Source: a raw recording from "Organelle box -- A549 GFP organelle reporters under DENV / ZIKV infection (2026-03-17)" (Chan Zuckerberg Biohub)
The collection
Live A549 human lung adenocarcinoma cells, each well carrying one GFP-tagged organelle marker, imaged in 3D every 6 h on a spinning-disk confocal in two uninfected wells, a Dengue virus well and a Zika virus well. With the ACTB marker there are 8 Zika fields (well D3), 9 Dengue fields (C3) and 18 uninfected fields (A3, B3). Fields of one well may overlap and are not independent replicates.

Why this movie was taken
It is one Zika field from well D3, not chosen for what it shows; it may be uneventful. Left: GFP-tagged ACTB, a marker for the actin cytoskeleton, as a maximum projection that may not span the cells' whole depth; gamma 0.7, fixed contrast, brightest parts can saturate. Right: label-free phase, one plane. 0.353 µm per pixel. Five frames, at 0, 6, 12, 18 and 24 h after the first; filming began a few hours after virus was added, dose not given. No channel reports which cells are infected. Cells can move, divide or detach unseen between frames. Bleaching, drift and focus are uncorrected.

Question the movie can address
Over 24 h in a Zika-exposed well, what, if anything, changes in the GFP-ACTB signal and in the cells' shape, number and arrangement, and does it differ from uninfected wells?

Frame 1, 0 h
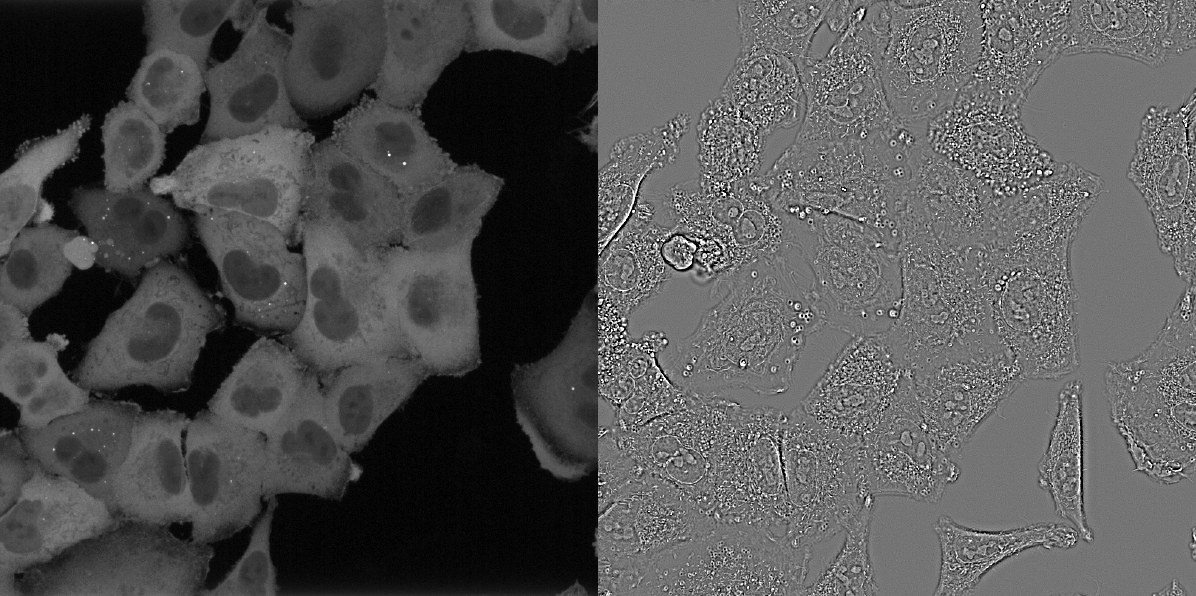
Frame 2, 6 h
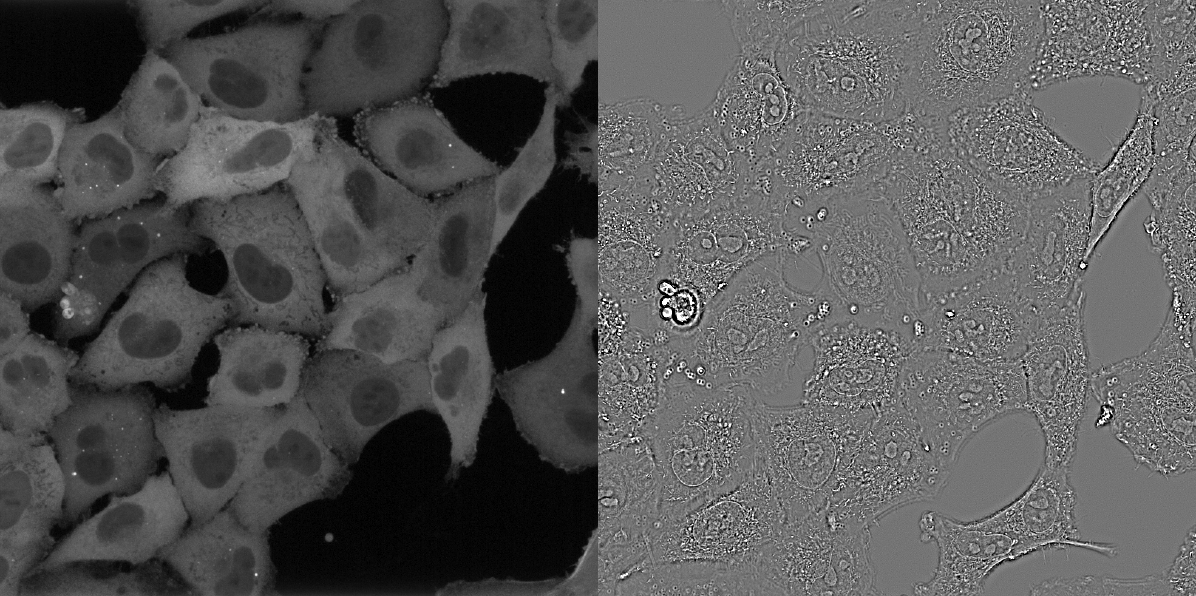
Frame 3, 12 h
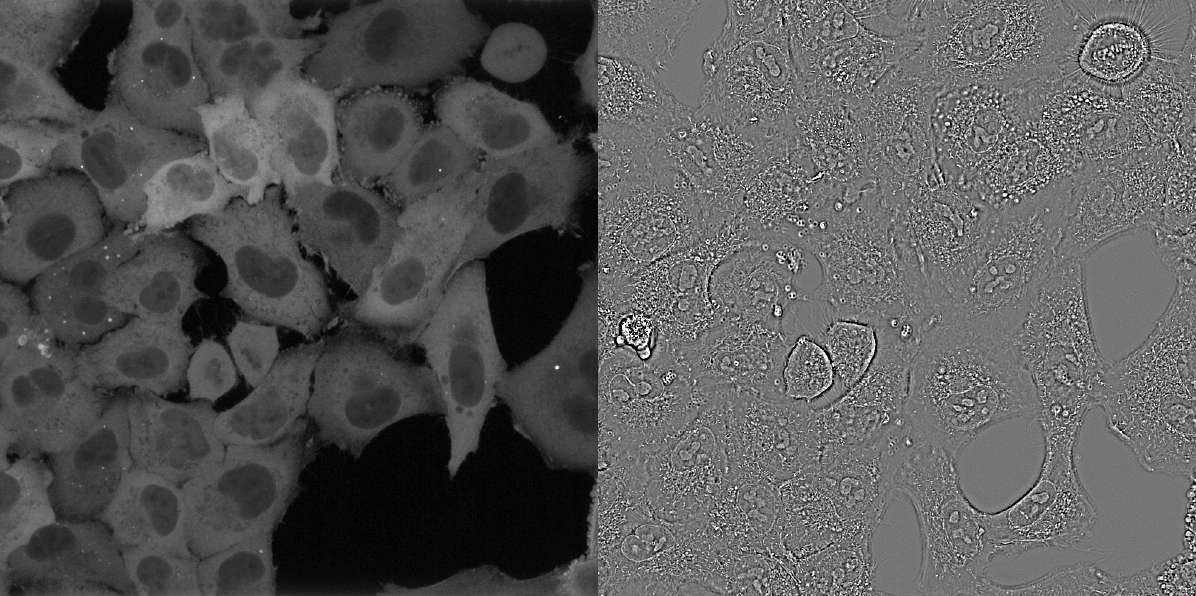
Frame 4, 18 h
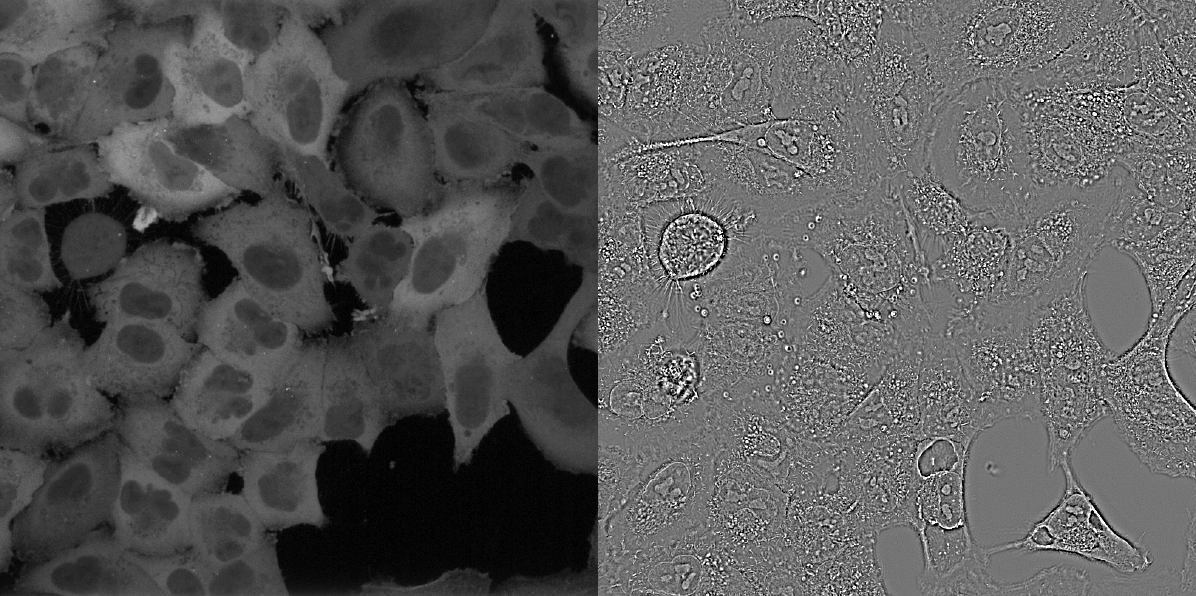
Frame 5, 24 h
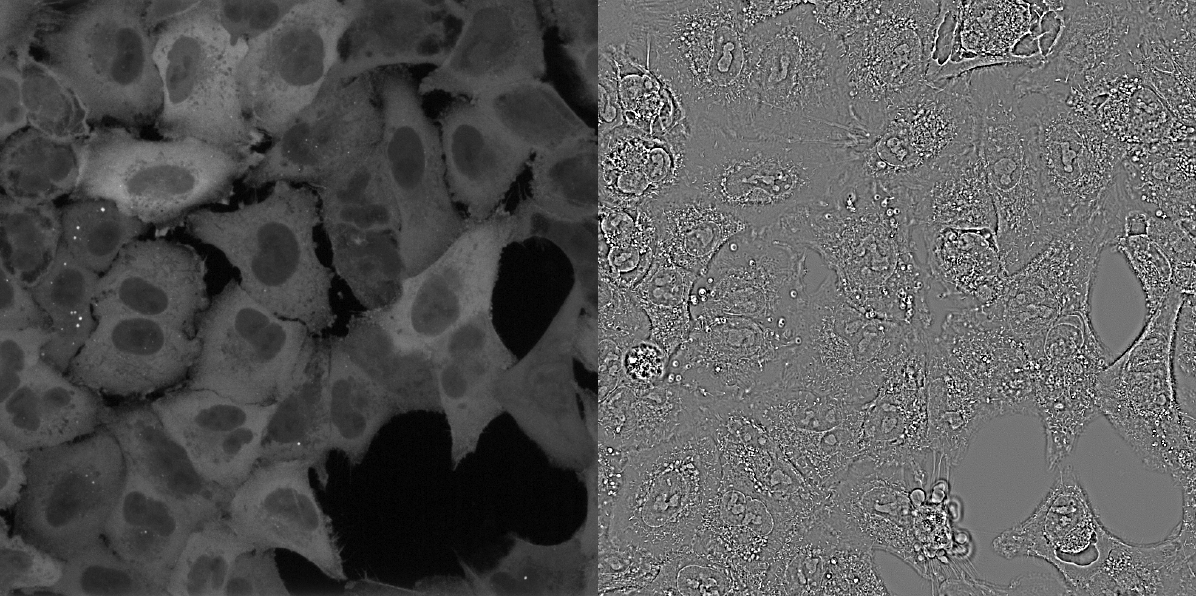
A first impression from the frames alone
Giant phase-lucent vacuoles arise within one 6 h interval and displace GFP-ACTB without collapse of the actin network. Seen: cells that were flat and granular one frame earlier hold smooth, bright-rimmed compartments. In the expressing cells these exclude GFP-ACTB and crowd the cytoplasm around the nucleus, while neighbours stay spread. Established: Zika can cause ER-derived vacuolation and paraptosis-like death. Inference: this is a late viral effect in a minority of cells, and the cortex stays intact while an internal compartment swells. The earlier notes found no vacuoles this large in three uninfected fields. Membrane identity and infection status are unknown.

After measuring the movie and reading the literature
Giant vacuoles in virus-exposed lung cells
At 24 hours of filming, about 15 of roughly 100 lung cells in two Zika fields and 4 of roughly 105 in two dengue fields held huge clear compartments, against none of roughly 90 cells in two uninfected fields; whether the virus caused them was not tested.

First, what is missing: no channel marks infection or the vacuole membrane, and each virus has one well. Cause and membrane are therefore inferred.

What is seen is clear. At 24 h about 15 of roughly 100 cells in two Zika fields and 4 of roughly 105 in two dengue fields hold giant compartments, against 0 of roughly 90 in two uninfected fields (totals by eye). These come from 96 shuffled phase-only tiles, masked but after I had seen several frames. No movie scored any at 0 or 12 h; at 18 h only three cells did, all Zika.

I followed three cells in the main movie. Two nearly GFP-negative cells at the lower right are flat at 12 h; at 18 h one holds a compartment about 13 µm across and the other two side pockets. A spread expressing cell at the top is unremarkable at 18 h and vacuolated at 24 h. Its vacuoles are dark in GFP and smooth in phase: linearised GFP is 0.023-0.038 inside, 0.098 in perinuclear cytoplasm and 0.138 in the peripheral strip. A maximum projection cannot make such holes, though it may fill them partly. In ZIKV_1 and DENV_8 the compartments lie inside a GFP-bright outline.

Three parts of the first reading need narrowing. Dengue fields show it too, so it is not Zika-specific; the single DENV_7 case is the weakest. 'Without collapse' fails for 1 of 3 cells vacuolated at 18 h, replaced by a blebbing remnant; the other 2 persist. Blebbing bodies also occur without a scored vacuole, so vacuole-to-death is only suggested. And GFP-ACTB is mostly diffuse, so it shows a cytoplasmic periphery, not an intact filament network.

Other results cut against a simple viral reading. The phase-ridge measure separates the groups at 24 h (4.75, 7.82 Zika; 3.20, 3.43 dengue; 1.49, 2.36 uninfected), but Zika fields were already higher at 0 h and denser throughout. Density is still a weak rival: DENV_7 matches uninfected coverage at 24 h, and two vacuolated cells sit at an open edge.

The best explanation is a late virus-induced vacuolation, probably the ER-derived, paraptosis-like effect described for Zika and, as ER-type vacuoles, for dengue. The primary Zika paper could not be opened. Macropinosome-derived swelling remains possible. What is left as new is only live GFP-ACTB with phase in A549 for both viruses.

The deciding test is viral antigen staining with ER and endosome markers and a fluid-phase dye at these hours, in replicate wells of matched density.

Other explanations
1. Macropinosome or late-endosome swelling (methuosis-like), about 25% for the membrane origin. For: large phase-lucent compartments; A549 carries a KRAS mutation and vacuolates this way with a drug (abstract). Against: nothing here separates it from ER swelling.
2. Well, plate-position, crowding or medium effect rather than virus, about 15%. For: one well per virus; textured coverage at 24 h 0.96, 0.98, 0.91, 1.00 in infected fields versus 0.91, 0.89 uninfected, and Zika fields denser from 0 h (0.82, 0.83 versus 0.60, 0.56). Against: DENV_7 at 0.91 matches uninfected and scored one cell; two vacuolated Zika cells sit at an open edge; Zika fields at 12 h (0.93, 0.97) scored none.
3. Gaps between cells, about 5% for the clear cases. For: DENV_7 has a smooth GFP-dark box at 12 h that may be a gap, so its single case is the weakest. Against: in ZIKV_1 and DENV_8 the compartments lie inside a GFP-bright outline.
4. Projection, focus or phase-reconstruction artefact, under 3%. A maximum projection cannot create a dark hole; it can only hide one or fill it in, which may explain the residual GFP. Phase is one plane, so vacuoles at other depths may be missed in any field. The holes appear in both channels.
5. Phototoxicity, about 5%. Against: uninfected wells were imaged at the same intervals and scored none.

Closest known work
Nearest opened: PMC6971992 (review, passages): time-lapse and electron microscopy of ER-derived vacuoles in Zika-infected cells, blocked by a class I PI3K/Akt inhibitor, leading to paraptosis-like death. Same phenotype class; differs in having an identified membrane and infection status.
PMC5470047 (Monel 2017, the primary paper; NOT opened, not in the open collection): HeLa, fibroblasts and astrocytes according to; I could not check A549 or its controls.
PMC9555206 (passages opened): 88% (217/247) of virion-positive neural progenitors vacuolated; fixed cells.
PMC7508361 (passages opened): paraptosis-like vacuolization in infected myoblasts.
PMC7697661 (passages opened): vacuoles in infected neural progenitors.
PMC5342458 (review, passages opened): dengue and West Nile also induce vacuoles, presumably from ER.
PMC9267113 (abstract only): drug-induced methuosis-like vacuolation in A549; rival mechanism.
Left as new: only live GFP-ACTB plus phase in A549 for both viruses at the same hours, not seen in the passages read.

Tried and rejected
Two automatic vacuole detectors returned zero even on vacuoles plain to the eye; their zeros are not evidence, and masked scoring plus the ridge fraction replaced them. 'Displaces ACTB' cannot be judged in the two lower-right cells, which have almost no GFP. 'Actin network intact' is not testable: GFP-ACTB is mostly diffuse and does not resolve filaments in these cells. Zika specificity is rejected because dengue fields also score. Vacuolation as an obligate step to death is not supported (1 of 3). ZIKV_2, ZIKV_3, uninfected2_4 and uninfected1_0 were not opened (limit of five).

